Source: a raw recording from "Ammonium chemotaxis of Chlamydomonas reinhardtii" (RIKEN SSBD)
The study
Live algae in ammonium-free medium (about 2 mm deep, 10^6 cells/ml under the published protocol) lie between two 20 mm agarose blocks, one with 21 mM NH4Cl and one with none, so a gradient develops by diffusion over 24 h. Wild-type strains, motility, phototaxis and ammonium-transport mutants and AGG1 transgenic lines were compared.

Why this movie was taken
It is one of three pf18 (CC-1036) recordings in the collection; this mutant has paralysed cilia and can glide but not swim. Colour photos from above show two dishes. Left: blocks at left and right, under even white light in the protocol; the ammonium block is not marked. Right: no blocks, a phototaxis assay under one-sided light (inferred from file names; direction unknown). Green is the algae's own pigment and reflects local density, from movement or growth; single cells are not resolved. Frames 1, 2, 3, 5 and 9 are at 0.0, 2.4, 6.9, 11.3 and 23.6 h from setup; the others are black (no photo). About 240 µm/pixel. Dishes were cropped, centred and rescaled; small shifts remain, and exposure, tint and glare vary.

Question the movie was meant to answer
Does the distribution of green change over about 24 h in each dish when cells cannot swim, and if so, where and when?

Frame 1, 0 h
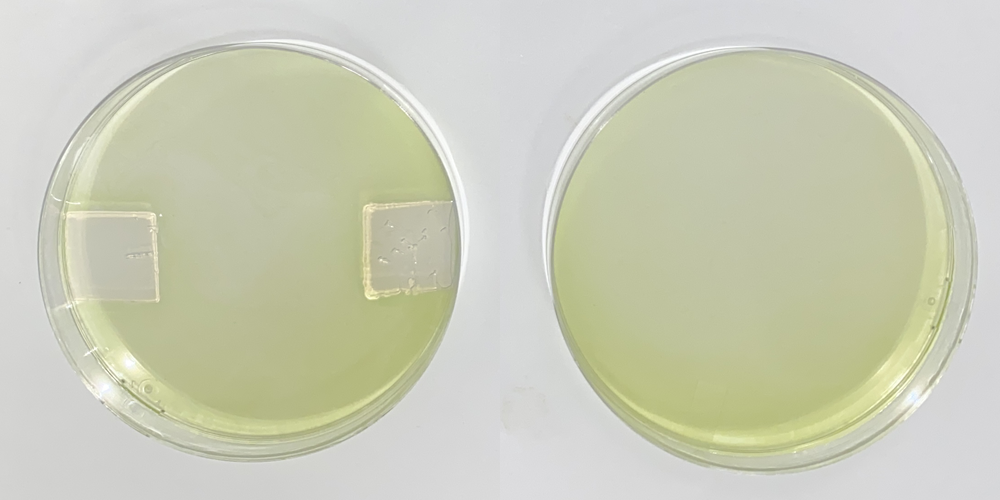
The dishes hold live *Chlamydomonas* whose two cilia normally pull each cell through water in a breaststroke, steered toward or away from light by the eyespot and, in this study, tested for steering along an ammonium gradient. Ammonium is a preferred nitrogen source, taken up through AMT-type transporters. The pf18 cells are known to lack the central-pair microtubules, so their cilia are paralysed. Intraflagellar transport motors can still pull cells along a surface, at about 1-2 µm/s in other work, but gliding cells often reverse, so net travel should be small. Unable to swim against gravity, most cells will probably settle through the 2 mm of medium within minutes to an hour.

One agarose block is now releasing ammonium. By diffusion alone, most of it should stay within two to three centimetres of the block over a day, although dilute ammonium could come close to crossing the roughly 5 cm gap between the blocks. The blockless dish asks whether the cells redistribute in one-sided light.

At setup, the algae are spread as a nearly smooth suspension: their chlorophyll tints both dishes, the blocks stay clear, and no distinct band of cells rings either one. The stronger tint toward the rim in both dishes, including the one without ammonium, probably reflects uneven lighting and the liquid edge, although uneven pouring is possible. This is the baseline for judging later changes.

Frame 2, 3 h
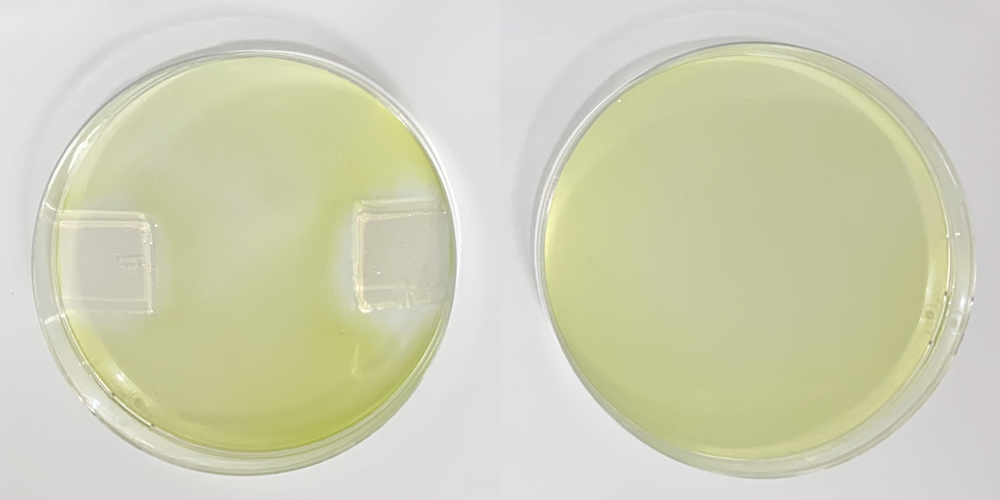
Cells have been displaced from around both agarose blocks, although pf18 cannot swim. By 2.4 h (the photo's setup time), a nearly cell-free zone borders each block, 4-5 mm wide in front of the right-hand one and about 2 mm at the left. A greener band lies just beyond, clear on the right, where it runs out toward the rim, and only faint on the left. The pairing of clear zone and band points to cells moving outward, rather than only bleaching or dying in place, and 2.4 h is short for growth to build the bands.

Gliding at 1-2 µm/s could cover this distance only if cells kept a steady heading, which their usual reversals make unlikely. More probably, solute leaving the agarose sets up slow density-driven flow that sweeps settled cells outward; drift along the salt gradient could add to it. Such flow could also carry ammonium farther than the earlier diffusion-only estimate. Because both blocks clear their surroundings, ammonium cannot be the sole cause, and the wider zone does not identify its source.

The blockless dish shows no clear one-sided gathering, consistent with failed swimming phototaxis.

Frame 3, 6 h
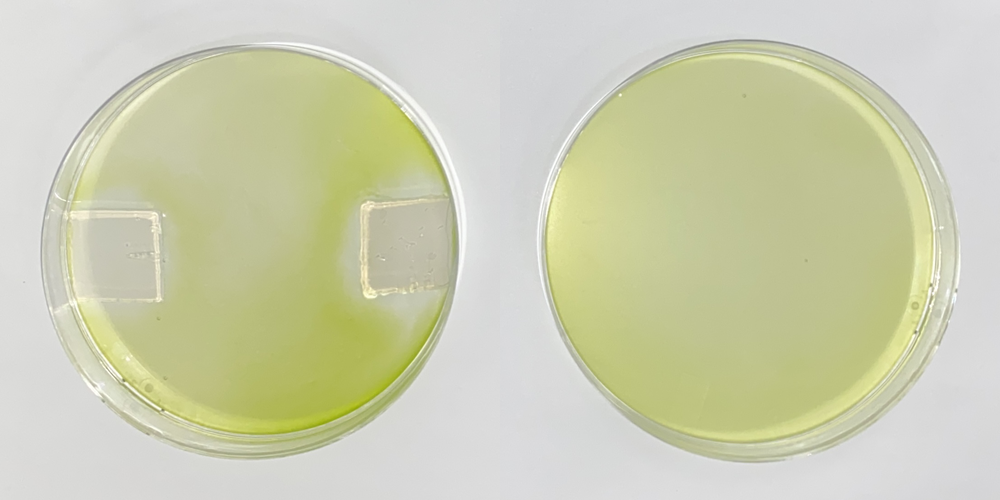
Cells or pigment are building up around the right-hand block, while the cell-free zones beside both blocks hold about the same width. By 6.9 h (setup time), the band facing the right block is denser and the greening extends along the rim on either side of it. The middle of the dish stays close to its earlier tint relative to the blockless dish, so it shows no clear loss of cells. The left block keeps only a faint band.

A clear zone that no longer widens weakens my earlier picture of continuing outward sweep. The right side gains more green than the rest of the dish visibly loses, so it is probably adding pigment, as cells supplied with ammonium grow or rebuild chlorophyll, although 4.5 h is short for much division. Weak circulation, or gliding biased toward the block, could still be gathering some cells there, but neither is shown. The asymmetry would fit an ammonium source on the right, but a tilted dish could produce it too.

The blockless dish stays nearly even; its brighter left rim is probably lighting, so there is still no clear phototaxis.

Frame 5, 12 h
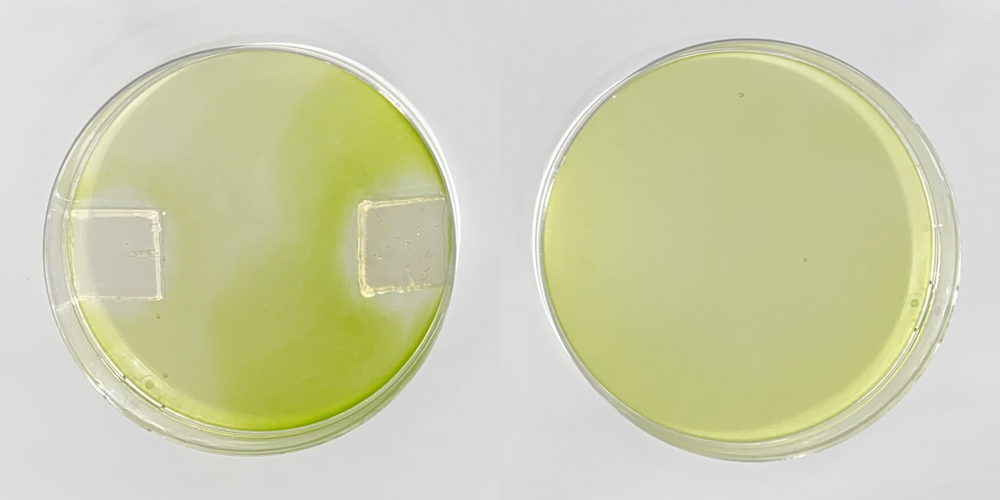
The cells on the right-hand side are now probably greening as ammonium reaches them. By 11.3 h (setup time), dense green fills broad lobes above and below the right block, and its edge has advanced toward mid-dish by about a centimetre in both lobes. Cells gathering toward the block alone would not push that edge away from it, so chlorophyll recovery and growth fit better than before. In other work, nitrogen-starved *Chlamydomonas* given ammonium gains biomass within 5 h, while chlorophyll and cell number recover over about a day (PMC4320484, PMC5704542).

The medium just ahead of the edge and the faint band at the left block keep about the same tint relative to the blockless dish, so the lobes are not visibly growing by emptying their neighbours. Slow flow could still carry ammonium and some cells; gliding cannot be separated from it here. The margin beside the right block has begun to tint but stays much paler than the lobes, which argues against strong accumulation at the source itself.

The one-sided greening strengthens the case for ammonium on the right. The same side deepens by about 12 h in the two other pf18 recordings, which makes a chance tilt less likely but not a shared one. The blockless dish stays even, with no phototactic gathering.

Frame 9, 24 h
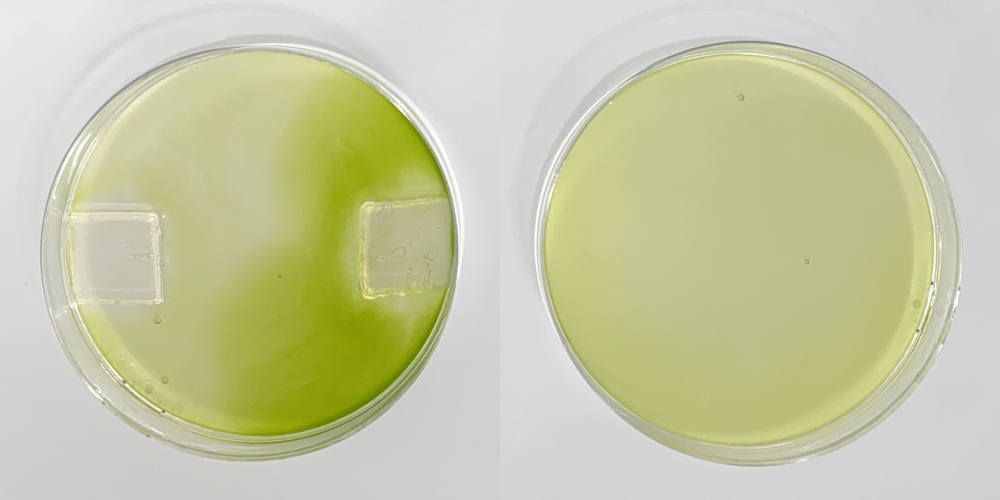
The cells on the right-hand side are now probably growing and making chlorophyll where they lie. Between 11.3 and 23.6 h (setup time) their green deepens strongly while the outer edges of both lobes barely move, by a few millimetres at most. The blockless dish does not deepen, which argues against exposure, and the 12 h interval allows time for division on ammonium.

The stalled edge adjusts my last note: greening should have kept spreading if ammonium were still advancing freely. Uptake by the dense cells is probably holding it back, or an early flow that carried ammonium and cells has weakened. Cells beyond the edge keep their earlier tint, so the boundary does not mark emptied medium.

The margin beside the right block is filling in: it is still much paler than the lobes, but its tint has roughly doubled and now exceeds that of the blockless dish, while the left margin stays clear. Leftover cells multiplying on ammonium, drift, or gliding from the lobes could each do this, with some scattered green light adding to it. In a lane assay elsewhere, pf18 showed no ammonium chemotaxis (PMC11621555), so gliding directed toward the block is the least likely of these.

The left side and mid-dish remain pale, supporting ammonium on the right. The blockless dish shows no phototactic gathering after a day. Cell counts would be needed to separate division from regreening.

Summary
*Chlamydomonas* normally swims with two beating cilia; pf18 cilia are paralysed, leaving gliding, settling, passive flow and growth to redistribute green. At 0 h the cells were nearly evenly suspended. By 2.4 h they had cleared from around both agarose blocks, with a clear greener band beyond the right block and a faint one beyond the left, probably because density-driven flow swept settled cells outward. By 6.9 h the right-hand band and neighbouring rim had greened further without visible loss from mid-dish. By 11.3 h dense lobes flanked the right block and their edges had advanced about a centimetre. By 23.6 h the lobes had deepened strongly, but their edges barely moved, and the margin beside the right block was tinting while the left margin stayed clear. Early flow probably set the clear zones and first bands; chlorophyll recovery and growth, fed by ammonium taken up through AMT-type transporters, probably made most of the later green. This suggests ammonium came from the right block. The blockless dish stayed nearly even.

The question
Yes in the block dish; no clear redistribution in the blockless dish. Without swimming, green cleared around both blocks and was already denser beyond the right one by 2.4 h (frame 2), intensified there by 6.9 h (frame 3), spread into lobes by 11.3 h (frame 5) and deepened with little further spread by 23.6 h (frame 9). Compared with frame 1, the blockless dish showed no phototactic gathering. Two other pf18 recordings deepen on the same side. The movie answers where green changed clearly, when only coarsely (four intervals), and why only partly. It does not show chemotaxis: flow, gliding, regreening and division are not separated, the ammonium block is unmarked, the light direction is unknown, and there is one dish per condition. In a lane assay elsewhere, pf18 showed no ammonium chemotaxis (PMC11621555).

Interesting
1. Both blocks cleared their surroundings by 2.4 h, as they did in the two other pf18 recordings and a pf14 recording. Block-driven flow could mask or mimic chemotaxis in any strain. Confidence is moderate for passive displacement, low for the mechanism. Test with killed cells or dense beads, two ammonium-free blocks and density-matched blocks; a gliding-defective pf18 double mutant would isolate gliding.

2. The lobes deepened after 11.3 h without spreading. Cells there may deplete ammonium before it reaches paler neighbours, or an early flow that carried ammonium and cells may have weakened. Confidence is moderate for local growth or regreening, low for uptake as the barrier. Test by mapping ammonium, counting cells, measuring chlorophyll per cell, and comparing AMT mutants in a pf18 background.

3. The margin beside the right block greened between 11.3 and 23.6 h, to a tint above that of the blockless dish, while the left margin stayed clear. Leftover cells may have multiplied on ammonium, or cells may have drifted or glided in; scattered light from the lobes may add some tint. Confidence is moderate for real greening, low for how cells got there. Test by tracking single cells on the dish floor and seeding cells into both margins.

